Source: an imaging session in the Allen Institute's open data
# Inhibitory neurons in the visual cortex of a mouse that stopped working

When this mouse stopped running, the inhibitory neurons of its visual cortex did not go straight back to rest. The majority, which running excites, lost half their extra activity in under 10 seconds. A small group, mostly near the surface, which prefers rest, took about 45 seconds to come halfway back. From roughly 15 to 40 seconds after the stop, both groups were quiet.

That gap is one of several things revealed by a mouse that performed poorly. It spent an early training session licking on speculation, running, and finally sitting motionless. Its interneurons behaved differently in each state. Through all three they kept reporting which pattern stood on the screen, even after that pattern had not moved for 15 seconds.

## The circuit and the experiment

Cortical interneurons release GABA and control when their neighbours fire. Other work divides them into families. Parvalbumin cells inhibit cell bodies, somatostatin cells inhibit dendrites, VIP cells mainly inhibit other interneurons, and the cells of layer 1 sit among long-range inputs at the surface. Here all families carried the same calcium indicator, jGCaMP8s, so any family name given to a recorded cell is a guess.

The mouse was a female of four and a half months. Eight planes in primary visual cortex, each 400 µm wide and between 34 and 302 µm deep, were imaged about 11 times a second for an hour. They span roughly layers 1 to 3, so "deep" here means lower layer 2/3. They held 460 active interneurons, counting cells seen in two planes only once. Activity is given as ΔF/F, the percentage rise of fluorescence over baseline.

The task was an early stage of change detection. A stationary grating stayed on the screen and turned by 90° at unpredictable times, 308 times in all. A lick within a second earned water, and an early lick postponed the change. On 24 changes water came free, mostly after a string of misses. There were four gratings: 0° and 180° share one orientation, and 90° and 270° share the other. In the published protocol a black–white edge lies at the centre of the screen (Groblewski et al., 2020), so the two members of a pair should have their dark and light bars swapped.

During two spells of licking, the mouse caught 38 of 48 changes. It also licked at 4 of 6 sham changes, when the screen stayed the same, so how much it really detected is uncertain. After minute 28 it caught only 2 of 176. Three states are compared below: checking the spout with repeated licks (14 minutes), running (13 minutes), and stillness with neither licking nor running (20 minutes). All the long spells of stillness came in the second half-hour.

## Cells that prefer rest gather near the surface

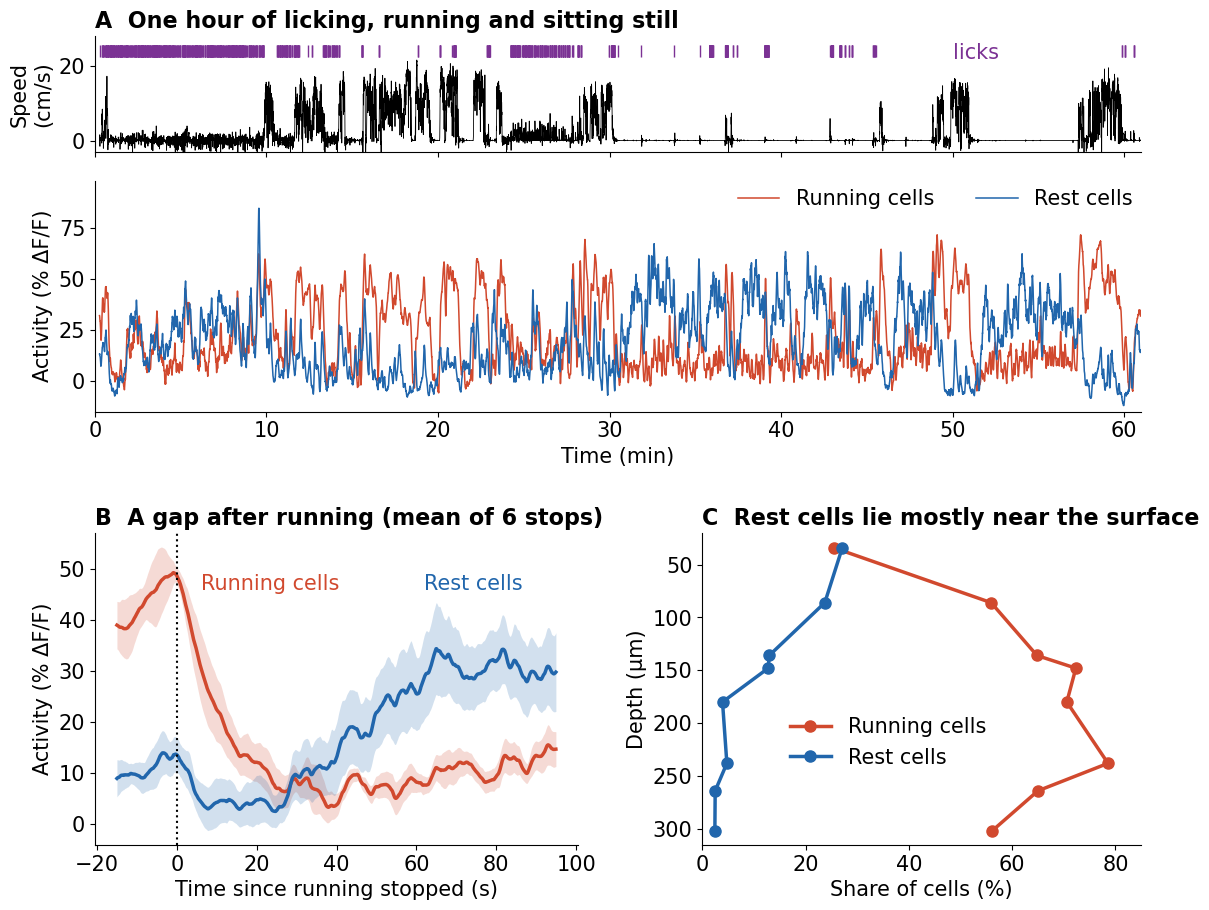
Running raised mean activity from 13% to 35% ΔF/F, as expected from reports that it excites several interneuron families during visual stimulation (Pakan et al., 2016). In 287 cells, 62% of the total, activity was clearly higher during running in both the earlier and the later part of the session. These running cells went from 10% in stillness to 47%. Another 54 cells, or 12%, consistently did the opposite, falling from 30% to 9%. I call them rest cells. Almost no cell switched from one group to the other.

Rest cells made up 26% of the interneurons at 34–86 µm, 10% at 136–180 µm and under 5% at 238–302 µm. In the top plane, within layer 1, they were as common as running cells, 16 against 15. They did not form patches: a rest cell's nearest neighbour was another rest cell 17% of the time, just as chance predicts.

A general dimming of the tissue does not explain them. Uncorrected fluorescence fell during running in 45 of the 54. The neuropil, the surrounding mesh of labelled axons and dendrites, brightened around 53 of them.

The two groups were opposed only across changes of state. Averaged over half a minute, their activity was negatively correlated (−0.41), simply because running and rest alternated. From second to second they rose and fell together (0.59 to 0.77, depending on state). They probably share fast excitation, while a slower signal moves their activity in opposite directions.

Bugeon et al. (2022) found that an interneuron subtype's state preference tracks its acetylcholine receptors, with rest-preferring subtypes expressing more of the inhibitory kind. The Lamp5 family, which is common in layer 1, favoured running on average, but one of its subtypes, a putative neurogliaform cell, preferred rest. That subtype is my best guess for the rest cells. The same study found parvalbumin basket cells preferring rest, yet few deep cells did so here. The ever-present grating may account for the difference.

## Rest cells stay low for most of a minute after a run

Six runs were followed by more than 100 seconds without running. After these stops, running cells lost half their extra activity in 6–8 seconds, while the wheel was still settling. Rest cells on average first fell further, from 12% to 4%, and then climbed to 30%, passing halfway at about 45 seconds. All four stops that ended in stillness showed the recovery, with halfway times of roughly 30 to 45 seconds. After the other two, the mouse checked the spout. In one case the rest cells had not recovered by 95 seconds, and in the other they rose at 65 seconds, just as a new grating and a reward arrived.

The gap remained when only motionless moments were compared. Between 10 and 30 seconds after a run, rest cells averaged about 5% ΔF/F, against 34% once more than 70 seconds had passed. The whole population averaged 6% against 15%. The early figures come from only about 100 seconds of stillness, spread over 11 stops, and about a quarter of all cells did not share the dip. In uncorrected fluorescence, the recovery was five to six times larger in the rest cells than in the neuropil around them, which argues against a slow optical effect of blood flow.

The whole hour shows the same difference in timing. Running cells were best predicted by the last 1–2 seconds of wheel movement, which explained 60% of the variance of their mean activity in held-out data. Current movement explained a tenth at most for rest cells, but movement over roughly the last half-minute explained 39%.

A smaller dip needed no run. After ten free rewards given to the resting mouse, which usually twitched or licked, rest cells fell from 35% to 22% and were back within about 40 seconds. Unrewarded changes had no such effect. The cells may therefore follow fading arousal more than running itself.

Activity in cortical acetylcholine axons is known to decay slowly after locomotion, along with pupil size (Reimer et al., 2016). A lingering modulator could hold rest cells down after the drive to running cells has gone. If so, the dendrites in layer 1 may be unusually free of inhibition just after a run. That is a guess, since neither dendrites of excitatory cells nor acetylcholine were measured.

## A speculative lick recruits more interneurons than the stimulus

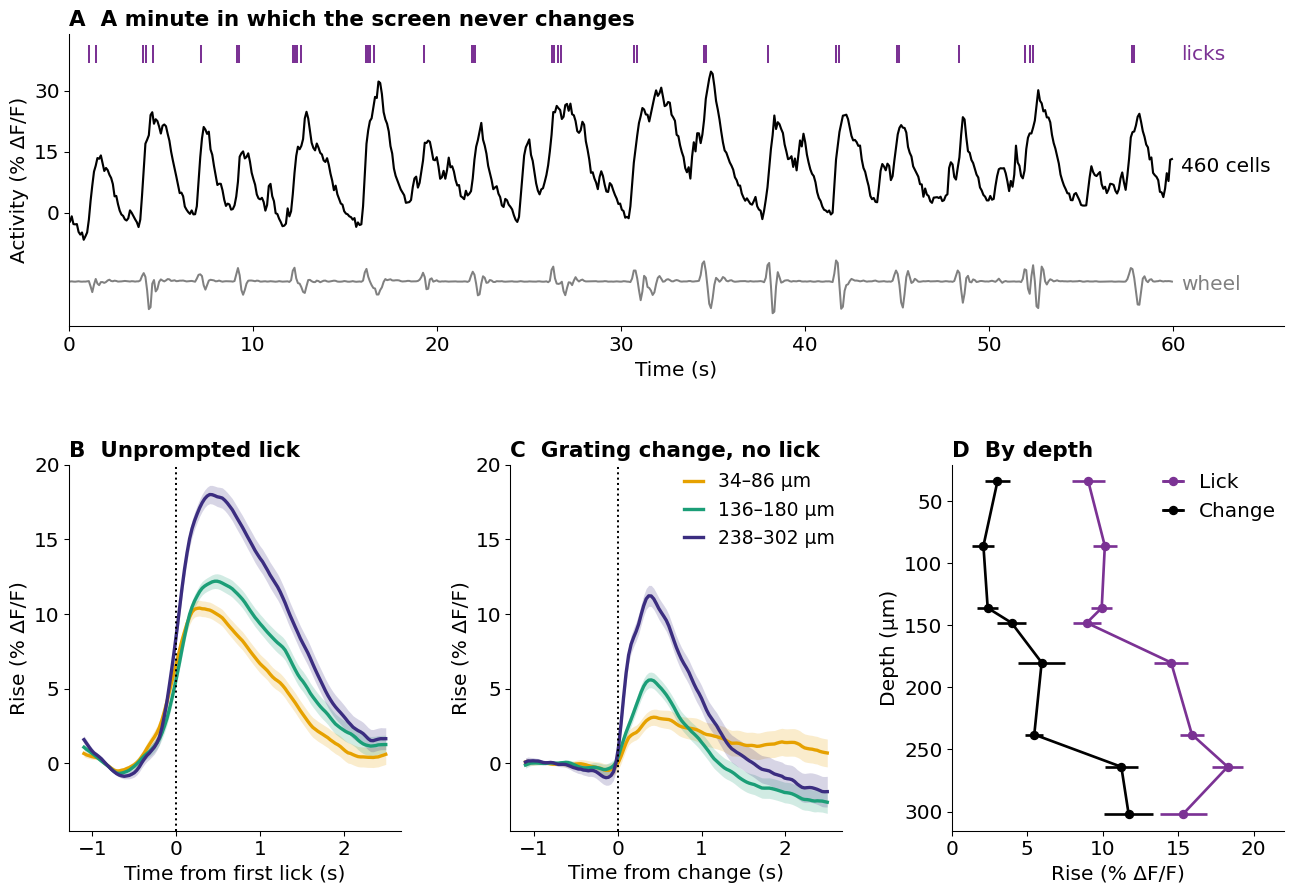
While checking, the mouse gave a short bout of licks about every 3.6 seconds and jerked the wheel as it did so. Almost every bout came with a wave of activity. Across 179 bouts made in front of an unchanging screen, 434 cells (94%) were significantly excited and 5 were suppressed. The mean rise was 13% ΔF/F, against 6% for a grating change without a lick. Licks began from troughs of activity, which flatters the comparison, but changes that began from equally low activity still gave only 8%.

The wave started about 0.3 seconds before the tongue touched the spout and peaked 0.4 seconds after. Cells joined it in a repeatable order spanning about 0.2 seconds (correlation 0.80 between separate sets of bouts). This order bore little relation to their order after a visual change (0.14), which suggests that the two events enter the circuit by different routes. Displacement of the tissue should dim some cells and brighten others, whereas this wave had one sign and survived full subtraction of the neuropil in 92% of cells.

The wave is unlikely to be a specific command to lick. It did not reliably lead the wheel movement, and it grew with the size of that movement (correlation 0.47). Nineteen wheel twitches without a lick produced a similar rise, 12%. Waves also arose in the still mouse, at a similar rate of about 14 a minute, although less regularly. The likeliest source is a brief surge of arousal and body movement, which during checking fell into step with the licks.

## The change signal is strongest deep, whether or not the mouse responds

Across 233 changes with no lick or reward nearby, 74% of cells were excited and 8% were suppressed. The excited share rose from 52% in the two top planes to 92% in the three deepest. The response over the first half-second grew almost fourfold, from 2.5% to 9.5% ΔF/F. Sham changes evoked nothing. The lick wave also grew with depth, but less than twofold, from about 9% to 17%. Superficial cells were thus weighted towards the animal's own activity, while deep cells carried both signals. This fits visual input arriving from layer 4 below, and state signals reaching every imaged depth.

Deep cells responded in two steps, one complete within about 0.1 seconds and another peaking near 0.4 seconds. Most strongly driven cells reached half their peak between 0.05 and 0.25 seconds, again in a repeatable order (0.82). The top plane was slowest, but depth predicted timing poorly overall, so there was no clear upward sweep.

The first step was similar for changes the mouse caught and changes it sat through, 7.0% against 5.7%, a difference within the noise. This leaves out catches with very early licks, whose wave overlaps the step; with them, caught changes gave about 10%. Running raised the step to 8.0%. Later activity was much larger on caught changes, 18% against 8%, as the accompanying lick wave would predict. The response to ignored changes did not weaken over the hour. The mouse's failure in the second half was therefore not a failure of the change to reach this circuit.

## Interneurons keep reporting a picture that does not move

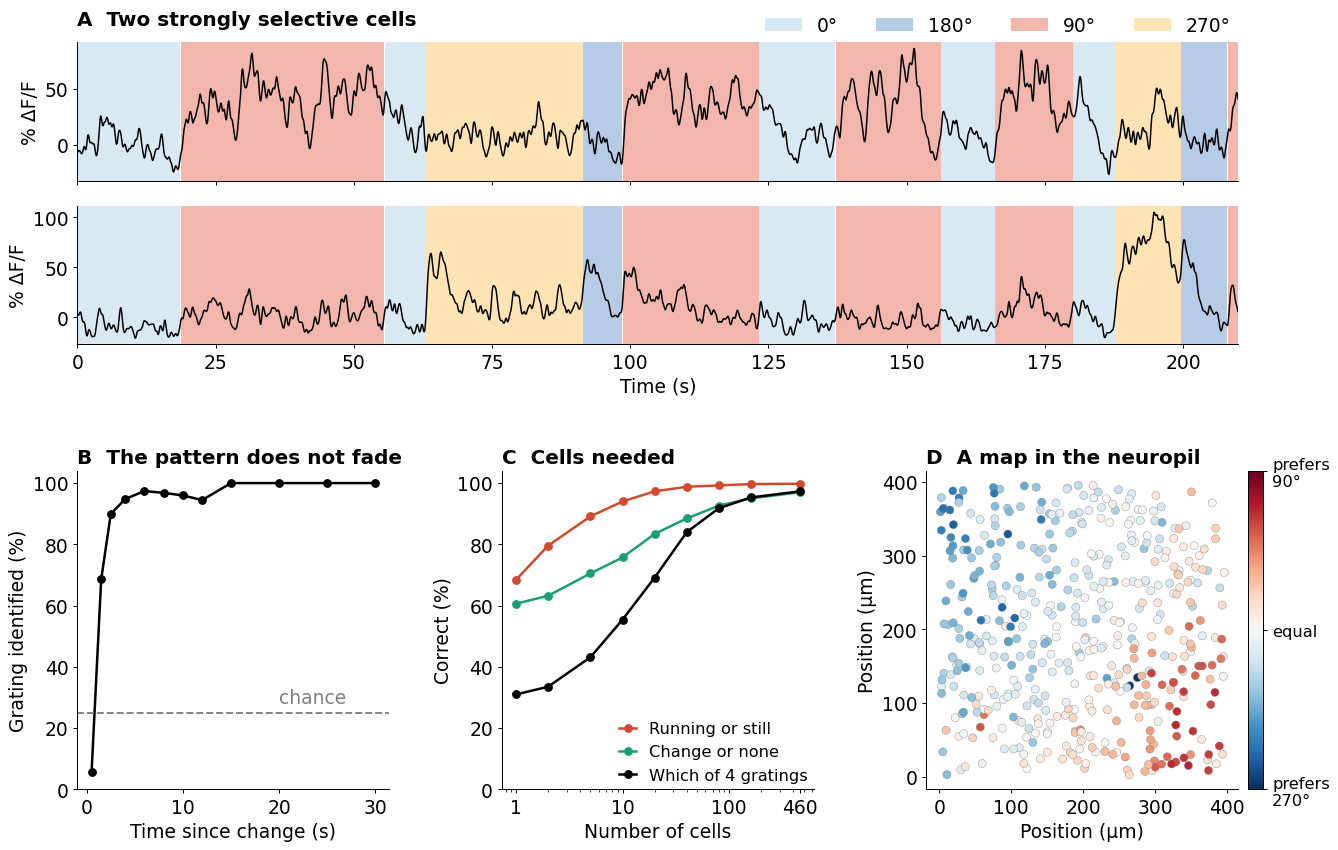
The burst after a change subsided within two seconds, but it left a pattern behind. Between 4 and 6.5 seconds after the change, 80% of cells still depended on which grating was showing, after allowing for running, checking and time in the session. Their preferences held from one half of the session to the other (correlations 0.76 to 0.79).

Orientation mattered to 269 cells, and 237 of these preferred the 90°/270° pair. One orientation thus kept the whole population about 5 percentage points of ΔF/F more active than the other. More surprisingly, 233 cells distinguished 90° from 270°, although the orientation was identical: 136 preferred one and 97 the other. Only 96 cells distinguished 0° from 180°. Light leaking from the screen could not produce such opposite preferences among intermingled cells.

One second of population activity, taken six seconds after the change, identified the grating on 97% of held-out trials. Guessing gives 25%, and knowing only that the orientations alternate gives 50%. The same readout was right for all 54 gratings that lasted 15 seconds, which occurred in every state, and for all 10 that lasted 30, nine of them during checking. It scored 98% in the still, unresponsive mouse and 94% during running. The pattern was not fully independent of state: a readout learned in stillness scored 89% during running, but the reverse scored only 61%.

This lasting pattern was slow to turn over. It still favoured the old orientation for the first second after a change, and named the new grating with 90% accuracy only after 2.5 seconds. Slow calcium decay probably contributes. The opening burst had its own information, identifying the new grating on 89% of trials when read separately.

The picture was spread more thinly across cells than the animal's state. Ten randomly chosen cells told running from stillness 94% of the time, but a change from no change only 77% and one orientation from the other 72%. For the four gratings, ten cells gave 55%, forty gave 84% and eighty gave 92%. Forty deep cells did better than forty superficial ones, 89% against 74%.

Interneurons are usually described as broadly tuned cells that pool their neighbours' output. These cells appear to retain information about where the bars lay, presumably because a bar or an edge stays over each receptive field and keeps driving it. Small eye movements may refresh that drive. Eye position was not available, so persistence in the cortex does not prove that the retinal image was steady.

## The neuropil reveals a map that the scatter of single cells hides

The preference for 90° over 270° changed smoothly across the 400 µm field in the inhibitory neuropil. A single gradient explained 58% of its variation, and pointed roughly the same way in seven of the eight planes. The preference between 0° and 180° formed a second gradient, on an axis about 50° away, which explained 33%. Cell bodies followed the same gradients at least as steeply, but differed so much from one another that the gradients explained only 7% and 3%.

The likely cause is the cortical map of visual space, in which opposite sides of the field look at different parts of a bar. The neuropil averages many cells and reveals that map, while each cell departs widely from it. Receptive fields were not measured, so this remains an interpretation.

Shared activity depended little on sideways distance. Cells in one plane had a mean correlation of 0.35 when under 50 µm apart and 0.31 when over 300 µm apart. Cells more than 200 µm apart in depth had only 0.18, but most such pairs included a cell in layer 1. Below that layer, cells over 150 µm apart in depth still had 0.26. The main division was thus between layer 1 and the cells beneath it, as expected from its distinct cell types and inputs.

## In stillness, a change is followed by a rhythm near 4 Hz

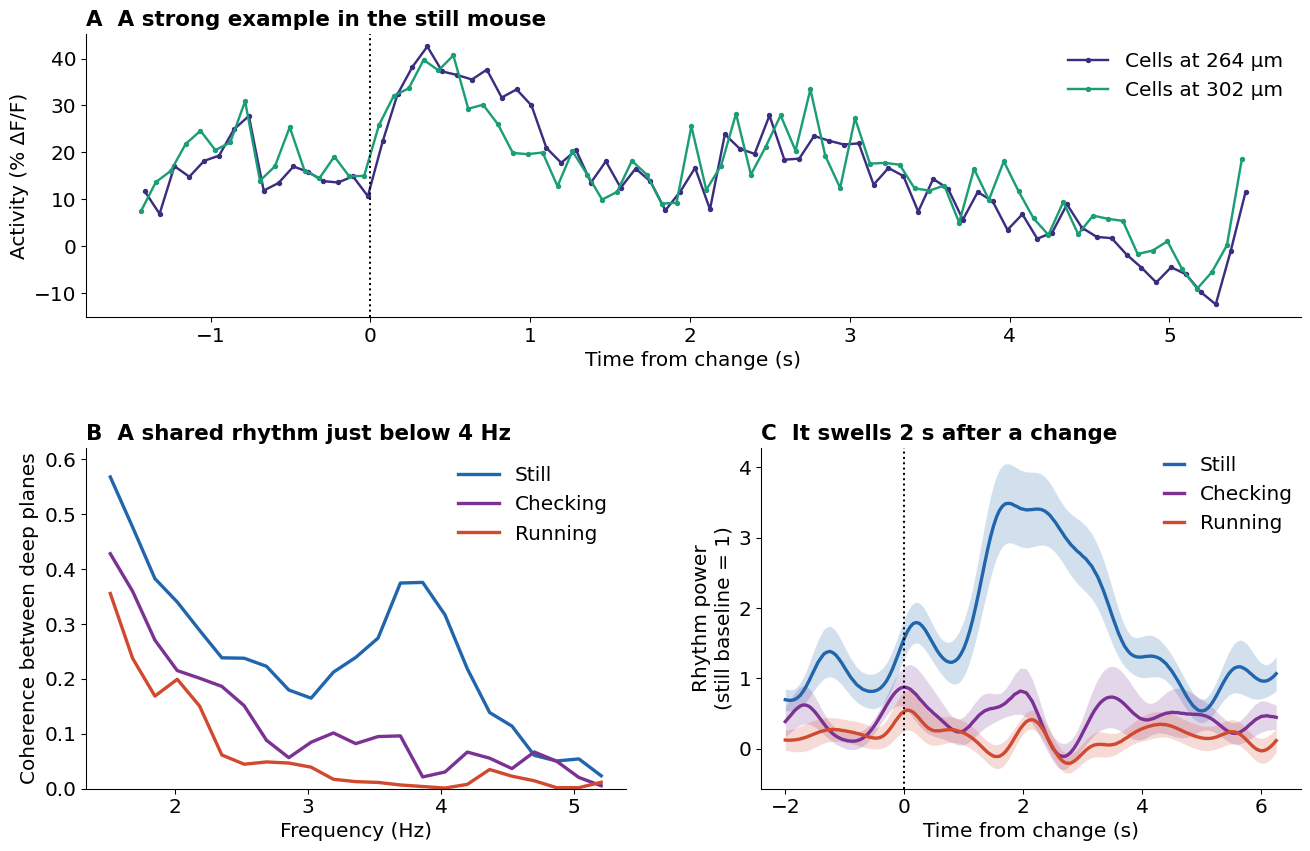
In the still mouse, the interneurons shared a small rhythm peaking at 3.7 Hz. Coherence between deep planes in this band, on a scale from 0 to 1, was 0.28 in stillness, 0.06 during checking and 0.01 during running. It stayed low during late runs, so the rhythm followed state and not simply the passing hour. Two-thirds of the cells were locked to it, including 84% of deep cells and over half of superficial ones. Of these 310 cells, 307 were within a quarter-cycle of the common phase.

A grating change strengthened the rhythm after a delay. Across 112 changes in stillness, its power rose 3.3-fold between 1.5 and 3 seconds, once the visual burst had subsided. All four gratings did this. Sham changes did not, and neither did real changes during running or checking.

The planes were scanned at slightly different moments, and their phase offsets matched a true rhythm near 4 Hz, not a faster one misread by slow sampling. Breathing can have a similar frequency and was not recorded. However, the rhythm had the same sign across cells and survived full subtraction of the neuropil in over half of all cells, which favours a neural origin.

It resembles the 3–5 Hz oscillation known from electrical recordings in mouse visual cortex. That oscillation can be evoked by visual stimuli and reduces responsiveness (Einstein et al., 2017), and it involves the visual thalamus (Nestvogel and McCormick, 2022). A loop between thalamus and cortex is the probable source here too. The rhythm does not seem to explain the slow return of rest cells, because it was already detectable in the few still periods soon after running.

## What this session adds

In this one mouse, the same interneurons carried a rhythm of four cycles a second, waves every few seconds, and an after-effect of running that lasted most of a minute. The mixture varied with depth, with visual drive and the rhythm strongest below and rest cells concentrated above. A stationary mouse was therefore not in one inhibitory state: the circuit differed according to whether the animal was checking the spout, had just run, or had long been still. Which molecular types the rest cells belong to, and whether the gap after running changes what excitatory cells do, remain open.

